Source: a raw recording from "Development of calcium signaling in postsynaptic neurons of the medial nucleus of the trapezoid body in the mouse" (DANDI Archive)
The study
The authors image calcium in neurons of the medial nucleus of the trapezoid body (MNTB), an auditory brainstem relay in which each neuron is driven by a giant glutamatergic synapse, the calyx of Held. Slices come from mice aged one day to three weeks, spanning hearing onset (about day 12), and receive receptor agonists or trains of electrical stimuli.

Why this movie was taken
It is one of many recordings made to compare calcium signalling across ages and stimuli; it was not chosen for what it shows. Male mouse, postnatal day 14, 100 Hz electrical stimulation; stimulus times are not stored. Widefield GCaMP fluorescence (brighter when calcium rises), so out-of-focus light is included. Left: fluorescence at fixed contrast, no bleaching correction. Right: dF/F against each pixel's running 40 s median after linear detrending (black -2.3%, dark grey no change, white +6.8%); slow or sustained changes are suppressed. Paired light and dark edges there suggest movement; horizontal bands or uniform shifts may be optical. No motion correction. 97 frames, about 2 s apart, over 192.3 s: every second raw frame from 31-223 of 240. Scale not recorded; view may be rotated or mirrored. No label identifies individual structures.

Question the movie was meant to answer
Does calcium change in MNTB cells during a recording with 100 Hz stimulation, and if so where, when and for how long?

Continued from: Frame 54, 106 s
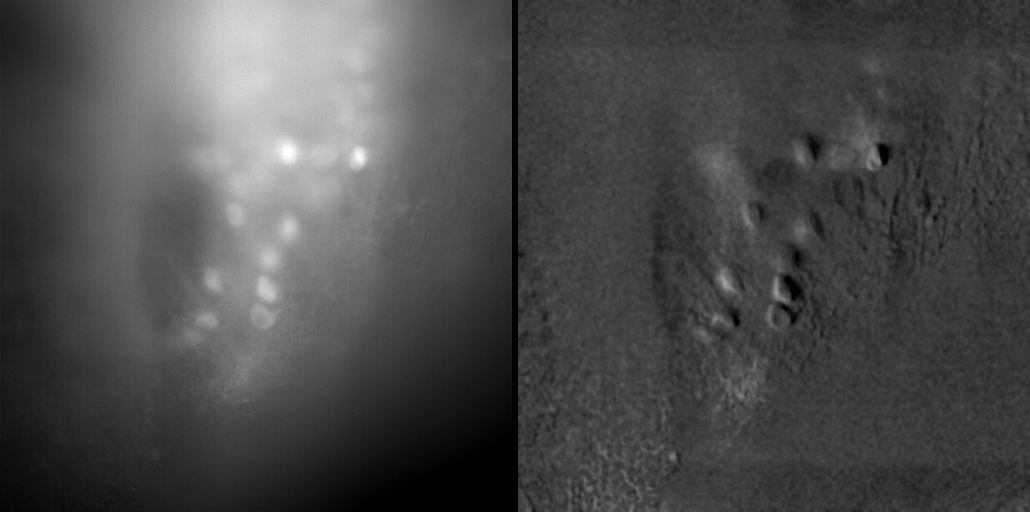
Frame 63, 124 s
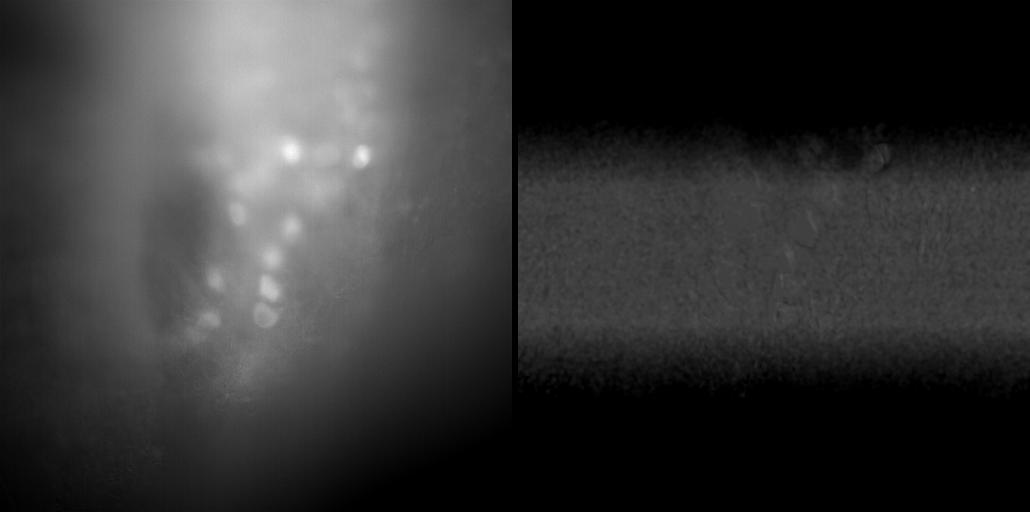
The somata that brightened at 92-94 s go on recovering, and no new calcium response appears in the clear MNTB somata. The upper flank soma falls from about a third above its earlier excess over its surroundings at 110 s to about a fifth at 122 s. The top column soma stays about 80% above until 110 s, then drops to about 55%. Slow clearance can explain the first. The second, with its long plateau, probably mixes calcium with altered focus. The running median has by now absorbed much of both, so dF/F shows them as little more than slivers.

The slice keeps relaxing, quickly to 112 s and then ever more slowly, moving the somata together away from the flank. The soma between the two bright ones loses its dF/F lightness by 112 s and is slightly dark by 118 s, yet it is still about a third above its earlier excess, so its tail was absorbed into the median rather than over. The out-of-focus patch beyond the upper flank soma fades along with the edges, which fits movement, focus or a calcium tail ending.

A neighbouring blurred patch, nearer the inner bright soma, goes from dark at 112 s to weakly light by 116 s and stays so to 120 s, while the somata move little. A deeper cell may have raised its calcium, though refocusing remains possible. At 124 s severe optical dimming hides the haze, so its fate is unknown.

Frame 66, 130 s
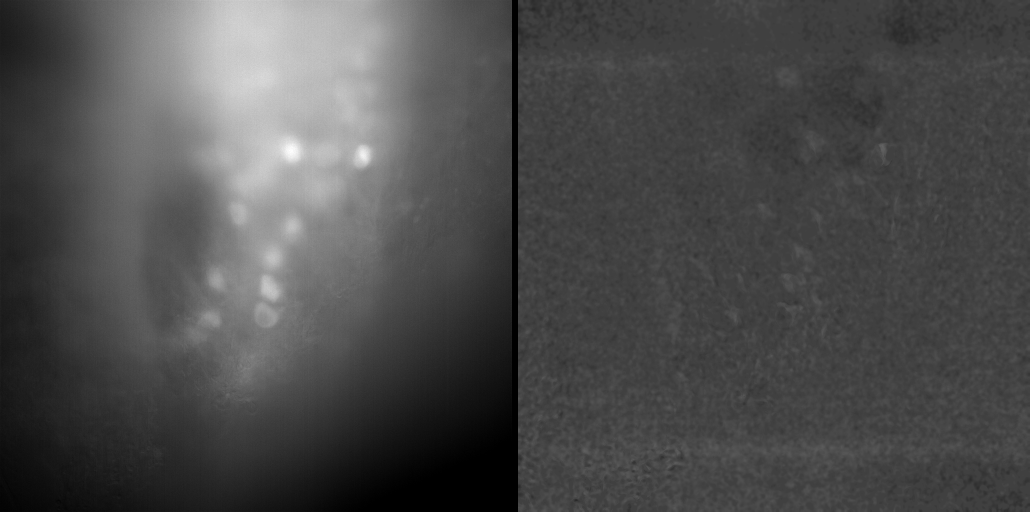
The MNTB cells show no shared calcium transient here, and the clear somata are nearly at rest. The central column and lower flank soma turn faintly light by 126 s and stay so to 130 s, but as partial patches and slivers beside a thin dark line in the lowest cell, with raw brightness almost steady. A small shift or refocusing explains that better than firing, which should fill each soma and then decay.

With the optical dimming gone at 130 s, broad rounded areas of haze around and beyond the two bright somata lie slightly below their median. Deeper cells there may have less calcium than in neighbouring moments, or brighter moments still to come may be raising their median; focus could also do this. The soma between the bright two looks weakly light at 126 s but not at 130 s; seen through the dimming's edge, that is not secure.

One small round spot deeper in the haze is light at 130 s, perhaps a single out-of-focus cell, but its onset was hidden.

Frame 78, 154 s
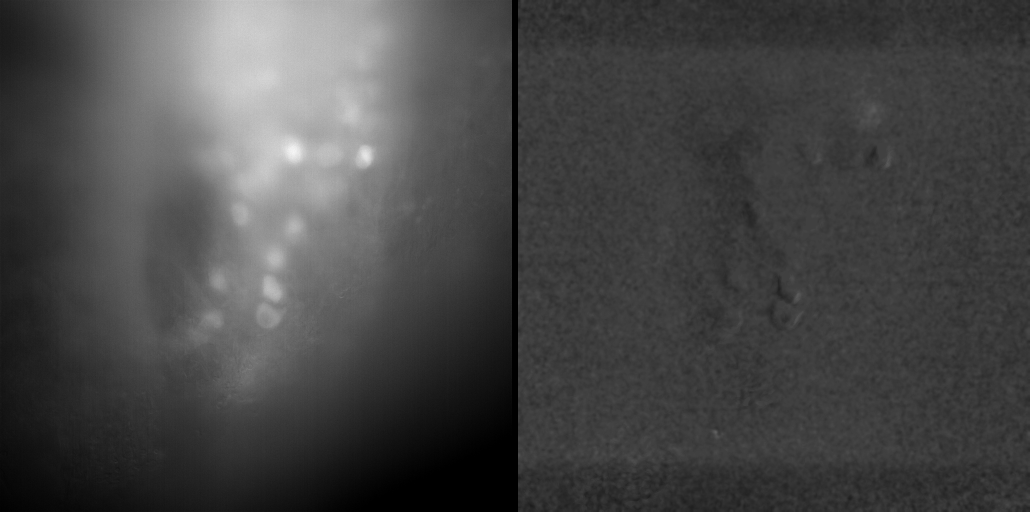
The clear MNTB somata show no shared calcium transient, but two different out-of-focus cells in the haze may have raised their calcium one after the other. A blurred patch deeper in the haze lightens from about 138 s, is strongest near 144 s and fades by 152-154 s, together with other deep patches. A second patch, about one cell width nearer the outer bright soma, lies below its median until about 142 s, passes it by 146-148 s, and is light and more distinct in raw fluorescence at 154 s. The slice moves far less than the distance between them, so one patch did not travel into the other. Calcium entry outpacing clearance could raise each, but both changes are under about 1.5% and take many seconds, so refocusing could too. Optical dimming at 150 s partly hides their course.

The soma between the two bright ones also becomes more distinct in raw fluorescence, growing slowly as the slice drifts, yet is slightly below its median at 154 s. That slow gain suggests focus rather than a transient.

Elsewhere the slice moves: somatic edges strengthen to 138 s, reverse by 142 s and nearly vanish at 146 s. By 154 s the somata have shifted together away from the flank, leaving the lowest cells with dark and light margins. Such reversals fit movement and focus, not firing.

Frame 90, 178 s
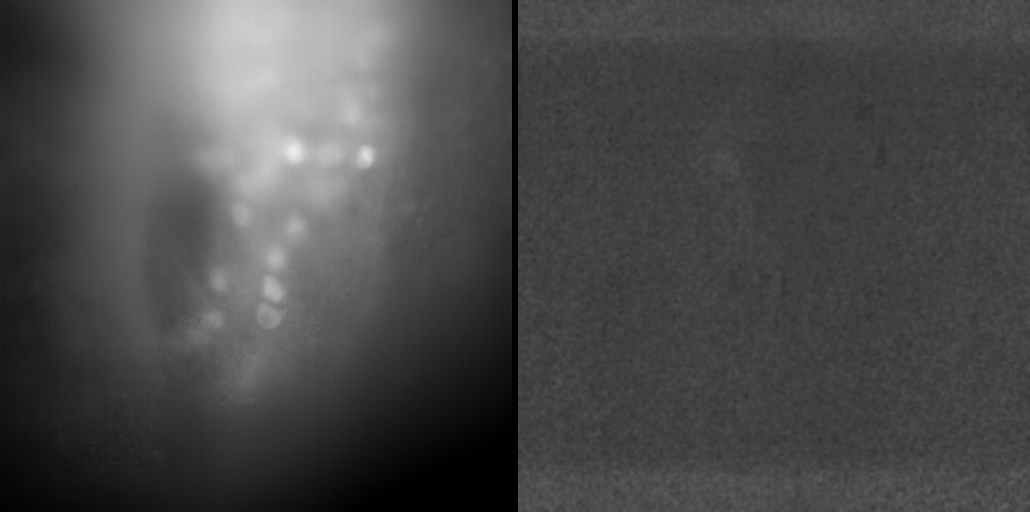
The MNTB cells still show no strong shared transient like that at 92-94 s, but the out-of-focus cell beyond the outer bright soma stays light in dF/F until 166 s, brightest at about 156-160 s. It fades by 170-174 s and falls slightly below its median by 178 s. The paired edges in the clear somata collapse between 162 and 166 s, so the patch outlasts most of the displacement. Compared with the haze around it, however, the patch keeps most of its added brightness, so much of the dF/F fade is the running median catching up with a lasting change. A cell recovering from a brief train should instead return to its earlier level. Altered focus, or a sustained calcium rise, fits better than a transient.

The soma between the two bright ones turns faintly light at 166-170 s, with some nearby haze, then returns toward its median by 174 s. A small calcium rise is possible, but its onset coincides with a small shift of the slice.

At 178 s, a blurred patch beyond the upper flank soma is weakly light while the clear somata are nearly still. A deeper cell may be raising its calcium, but one faint frame cannot establish it.

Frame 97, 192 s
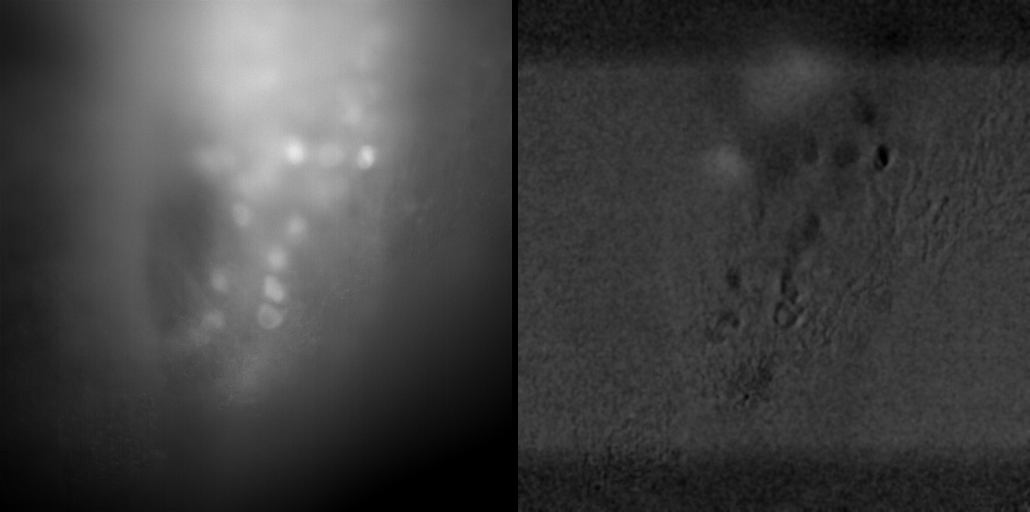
The MNTB cells end the recording without another fast, shared calcium transient; the slice appears to be drifting in position and focus. From about 182 s, the soma between the two bright ones, the column, the flank somata and the speckled patch below gradually darken in dF/F. The outer bright soma gains a paired edge, and texture spreads through tissue without clear somata.

The blurred patch beyond the upper flank soma, faint at 178 s, strengthens steadily to about 188 s and then holds, and a broader patch deep in the haze joins from about 184 s. Deeper cells may be slowly gaining calcium, but a brief train should produce a faster rise. Focus moving toward them, away from the clear somata, explains both signs more simply.

The cells that brightened at 92-94 s darken with this drift too, which shows that focus can change them. It does so by only about a tenth here, over tens of seconds and in all clear somata alike, whereas at 92-94 s selected cells gained 80-120% within 2-4 s while their neighbours barely changed. That event remains the best candidate response, although no stimulus times confirm it.

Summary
In the MNTB, a calyx of Held releases glutamate onto each principal neuron. The resulting spikes open calcium channels, and buffers, pumps and exchangers then restore rest. A 100 Hz train should therefore give GCaMP-expressing somata a fast, summed rise and a slower fall.

Until 90 s no cell showed this convincingly. The clear somata mostly carried paired edges that strengthened, reversed and faded together as the slice drifted. At 90-94 s the soma between the two bright ones, the top soma of the central column, the upper flank soma and blurred patches in the haze all brightened, while neighbouring clear somata barely changed. The haze patches lost about half their rise by 96 s; the three somata recovered over tens of seconds. This is the best candidate for driven calcium entry, although the slice jumped in the same steps. Later changes were slower and probably focus: a cell beyond the outer bright soma gained brightness from about 146 to 160 s and mostly kept it, and deeper patches strengthened from about 178 to 192 s while the clear somata darkened. Over the whole movie the somata moved together by about half a cell width.

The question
The movie answers partly. Calcium probably rose once, in three somata and in out-of-focus cells of the haze. The rise began between 90 and 92 s, or 92-94 s in the upper flank soma, and peaked near 94 s. The haze patches largely blended into their surroundings by 98 s. The middle soma about doubled its excess over its surroundings and was still a third above at 122 s. The upper flank soma rose about 80% without sharpening and lost half its gain in roughly 10 s. The top column soma nearly doubled and stayed high to about 114 s, partly perhaps through focus.

The remaining clear somata showed no response larger than about a tenth. Optical dimming, as at 48 and 124 s, hid the haze at other moments. Stimulus times are not stored. Another 100 Hz recording from this mouse jolts at nearly the same time, which suggests a shared protocol step but does not prove it.

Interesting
1. The middle soma is barely visible in raw fluorescence at 80 s but distinct at 124 and 192 s. It decayed until about 122 s, then slowly gained again to about 170 s without a transient. The late gain is probably focus (moderate confidence). Repeated z-stacks with a calcium-insensitive red marker would test this.

2. Only some clear somata filled at 92-94 s, and neighbours in the same moving tissue did not. Perhaps only some calyceal axons survived slicing or were recruited. Confidence is moderate to high that the response was uneven, low about the cause. Graded stimulation, glutamate-receptor block and patch recording of both groups would test it.

3. The two bright somata look filled and did not respond measurably, while the lowest central cell shows a bright rim and dim centre. In neonatal cortical slices, GCaMP-filled neurons were linked to injury and took no part in stimulus-evoked activity (PMC11232372). The same may hold here, but the lowest cell did not respond either, optical depth could explain the look, and the display saturates in the bright cores and could hide a small rise. Confidence is moderate for a nucleus, low for health. Confocal imaging with nuclear and viability dyes would help.

